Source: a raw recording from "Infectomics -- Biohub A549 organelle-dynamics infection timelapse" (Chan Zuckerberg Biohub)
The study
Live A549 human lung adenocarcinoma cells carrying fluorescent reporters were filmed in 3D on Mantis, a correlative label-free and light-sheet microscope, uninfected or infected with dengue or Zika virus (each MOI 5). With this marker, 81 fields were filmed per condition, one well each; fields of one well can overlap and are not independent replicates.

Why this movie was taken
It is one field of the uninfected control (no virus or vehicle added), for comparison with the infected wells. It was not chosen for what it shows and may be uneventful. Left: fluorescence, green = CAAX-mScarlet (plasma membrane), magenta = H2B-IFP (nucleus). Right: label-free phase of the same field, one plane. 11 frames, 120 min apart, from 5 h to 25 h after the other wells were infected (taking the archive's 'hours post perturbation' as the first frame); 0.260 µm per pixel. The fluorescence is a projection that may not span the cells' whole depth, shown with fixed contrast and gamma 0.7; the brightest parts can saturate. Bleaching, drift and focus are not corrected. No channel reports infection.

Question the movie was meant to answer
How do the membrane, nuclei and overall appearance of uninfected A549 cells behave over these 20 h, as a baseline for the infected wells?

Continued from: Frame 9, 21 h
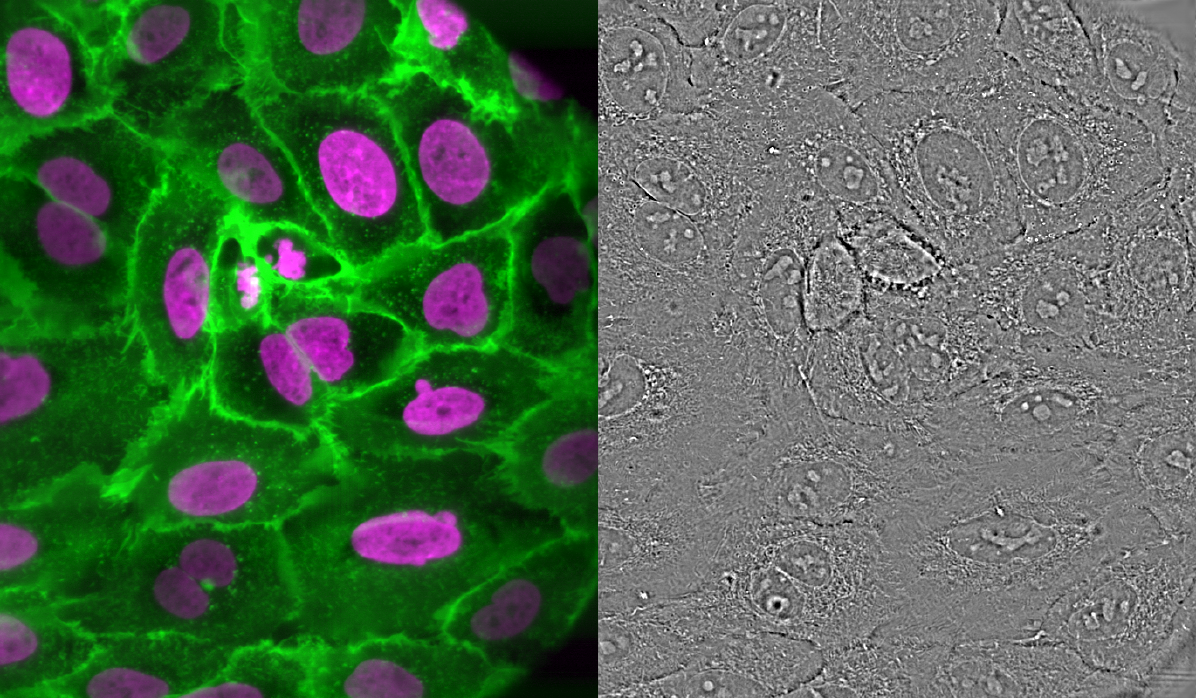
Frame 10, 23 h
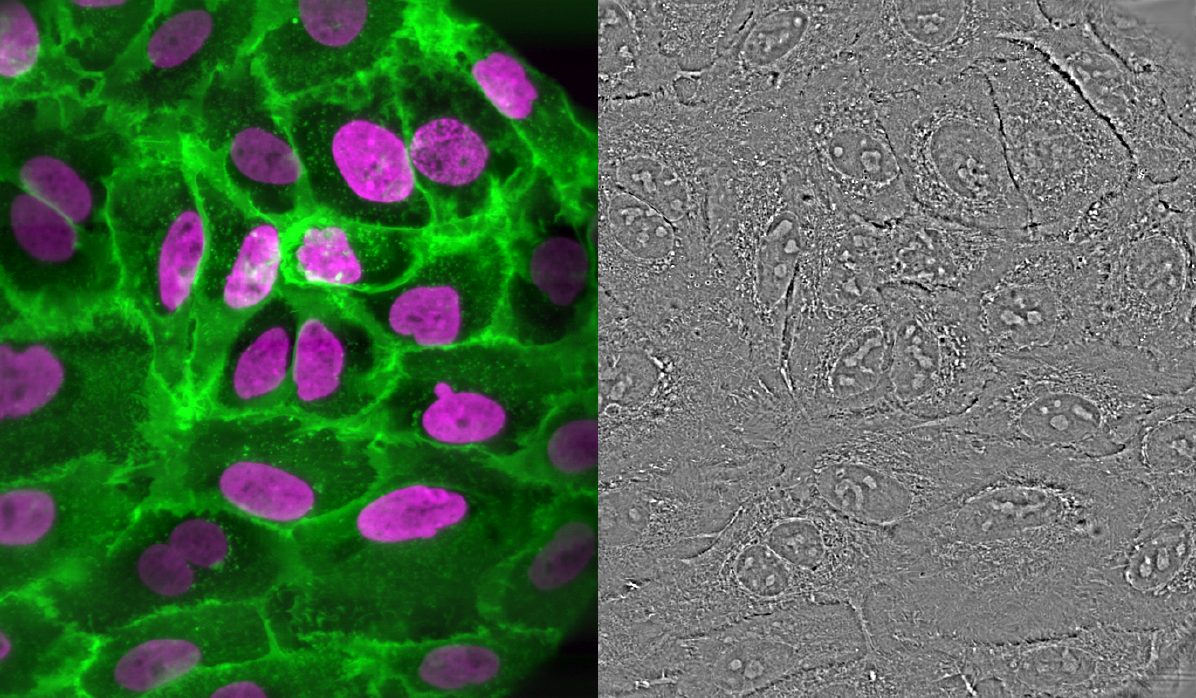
The second division is now clear: the compact pair has left telophase and entered interphase. Its dense chromatin masses, the left one about 5.5 by 11 µm, have expanded into broad nuclei, roughly 12 by 24 µm on the left, and phase now resolves nucleoli as the cells flatten. Together the two nuclei carry about as much H2B signal as the lobed nucleus did at 19 h, which supports it as their parent and makes death unlikely. The left daughter's nucleus is smooth, but the right one's is knobbly, so irregularity can arise or persist as a nucleus reforms; whether it is inherited from the lobed parent is a guess. I can no longer distinguish the chromatin knob. CAAX signal overlaps both nuclei, possibly endomembrane above or below them.

The earlier daughters stay paired across their border, and the notched nucleus has become oval, so that notch was not fixed.

In the upper-centre pair, the right-hand nucleus has turned coarsely speckled and shrunk in outline, and its nucleoli have faded in phase while its cell stays flat. The adjoining nucleus keeps sharp nucleoli in the same plane, so focus is an unlikely cause and prophase is likely. The abutting nuclei and one prominent budded nucleus persist.

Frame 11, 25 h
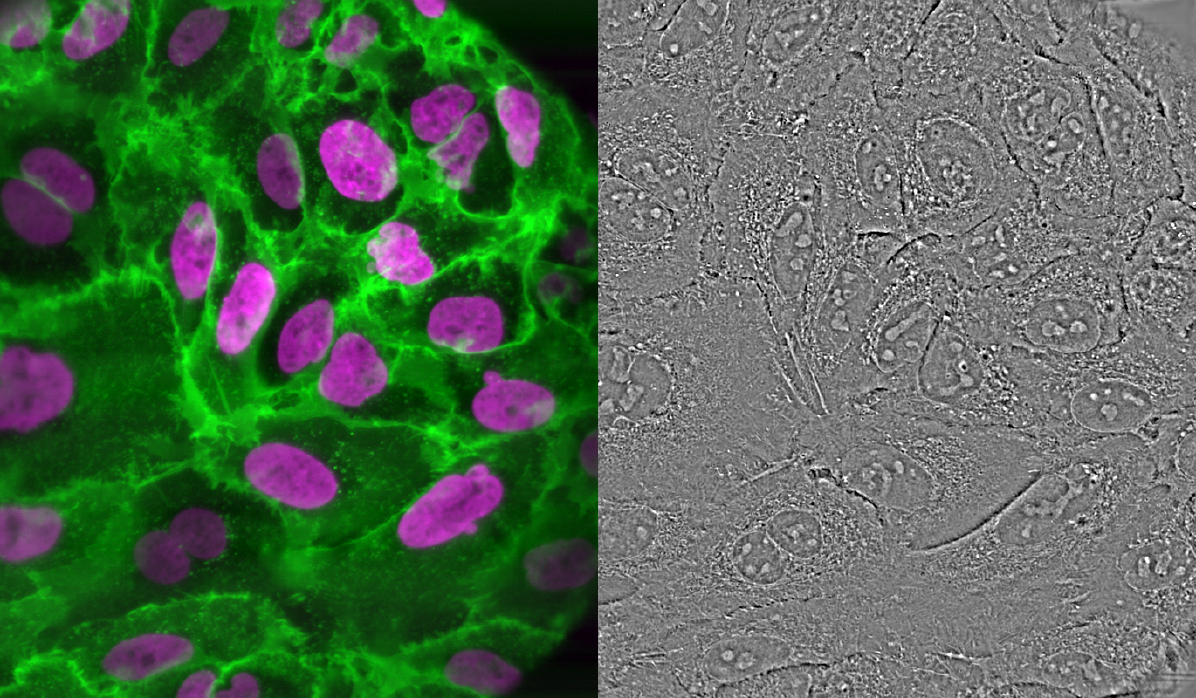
The upper-centre cell suspected of prophase has probably divided, the third division since 17 h and the fourth probable one in the movie. In place of its single speckled nucleus lie two smaller nuclei, about 175 and 190 µm², with a CAAX-mScarlet border between them, and phase shows nucleoli again, so the daughters have already rebuilt interphase nuclei. Together they hold about as much H2B as the single nucleus, which argues against a cell moving in. One daughter has a ragged edge with small H2B knobs, possibly micronuclei from chromosome missegregation. At the upper margin, two small nuclei with indistinct nucleoli also replace one larger nucleus; this could be a further division, but the field edge cuts it off.

The second division's daughters are dispersing: their nuclei went from about 20 to 43 µm apart as the cells spread. The right one remains knobbly. The first pair stays adjacent but offset, and the nucleus that was notched at 21 h and oval at 23 h is indented again, so its shape fluctuates rather than heals.

Budded and abutting nuclei persist in flat cells. Over 20 h, this baseline therefore includes migration, gap closure, four probable divisions and irregular nuclei, without clear new death.

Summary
A549 cells combine substrate adhesion, actin-driven spreading and cell-cell contacts into a sheet that stays mobile while it fills space. At 5 h they were flat and mostly in interphase, with microvillus-like projections, and bordered bare substrate. Between 5 and 7 h a cell beside the gap probably divided: two compact cells replaced it, each nucleus with about half its H2B. Cells then extended lamellae, slid past neighbours and left probable retraction fibres, and one presumed daughter stretched across the gap. By 11 h the lower gap was closed, so migration and spreading, some of it after division, probably closed it.

From 13 to 17 h contacts kept being remodelled: neighbours moved together, then separated, and some nuclei changed shape reversibly. Then more cells divided. A central cell rounded with condensed chromatin at 19 h and was replaced by two adjoining interphase cells at 21 h. A second, compact pair, probably in late telophase at 21 h, respread by 23 h and dispersed by 25 h. A third cell turned speckled at 23 h and was probably replaced by two daughters by 25 h. Several irregular nuclei persisted in flat cells.

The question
The movie answers the question partly. Once the gap had closed, uninfected cells here kept CAAX-bearing borders while remodelling them. Nuclei typically moved several to about 20 µm between frames, and one or two probably moved 45-60 µm, although uncorrected drift and 2 h sampling affect those matches. Gap closure is clear from 5 to 11 h. Rounding, condensed chromatin and brief phase-bright thickening occurred in dividing cells (7 h and 19-25 h), so none alone should be scored as viral damage. Budded, lobed and probably binucleate cells also existed without virus. I saw no clear new death, but a few compact, granular bodies were present at 5 h. A rounded cell showed under a tenth of its nucleus's earlier H2B, so low H2B in tall cells is not evidence of chromatin loss. One field sampled every 2 h cannot give reliable rates or show any difference from infected wells.

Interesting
1. Nuclear irregularity has different fates. The lobed cell probably divided, and one daughter stayed knobbly from 23 to 25 h, while another cell's daughter nucleus was notched at 21 h, oval at 23 h and indented again at 25 h. Some defects may be mechanical, others from chromosome missegregation. Persistence is fairly sure and lineage likely, since H2B totals match, but the cause is not known. Frequent 3D imaging with lamin and centromere markers would test this.

2. Two abutting nuclei stayed together from 5 to 25 h without visible division. No continuous CAAX line separated them, whereas two nuclei from separate cells that came into contact from 19 h kept a clear CAAX border. They probably share one cell after failed cytokinesis or fusion, perhaps in cell-cycle arrest. Binucleation is likely, arrest a guess. Optical sections, earlier filming and a FUCCI reporter would distinguish these.

3. Four probable divisions occurred, one beside the gap at 5-7 h and three in neighbouring cells between about 17 and 25 h, with a possible fifth at the upper margin. Closure clearly did not block division, but the late clustering may be chance or shared lineage, so confidence in coordination is low. Lineage tracking and spatial statistics across independent wells would test it.

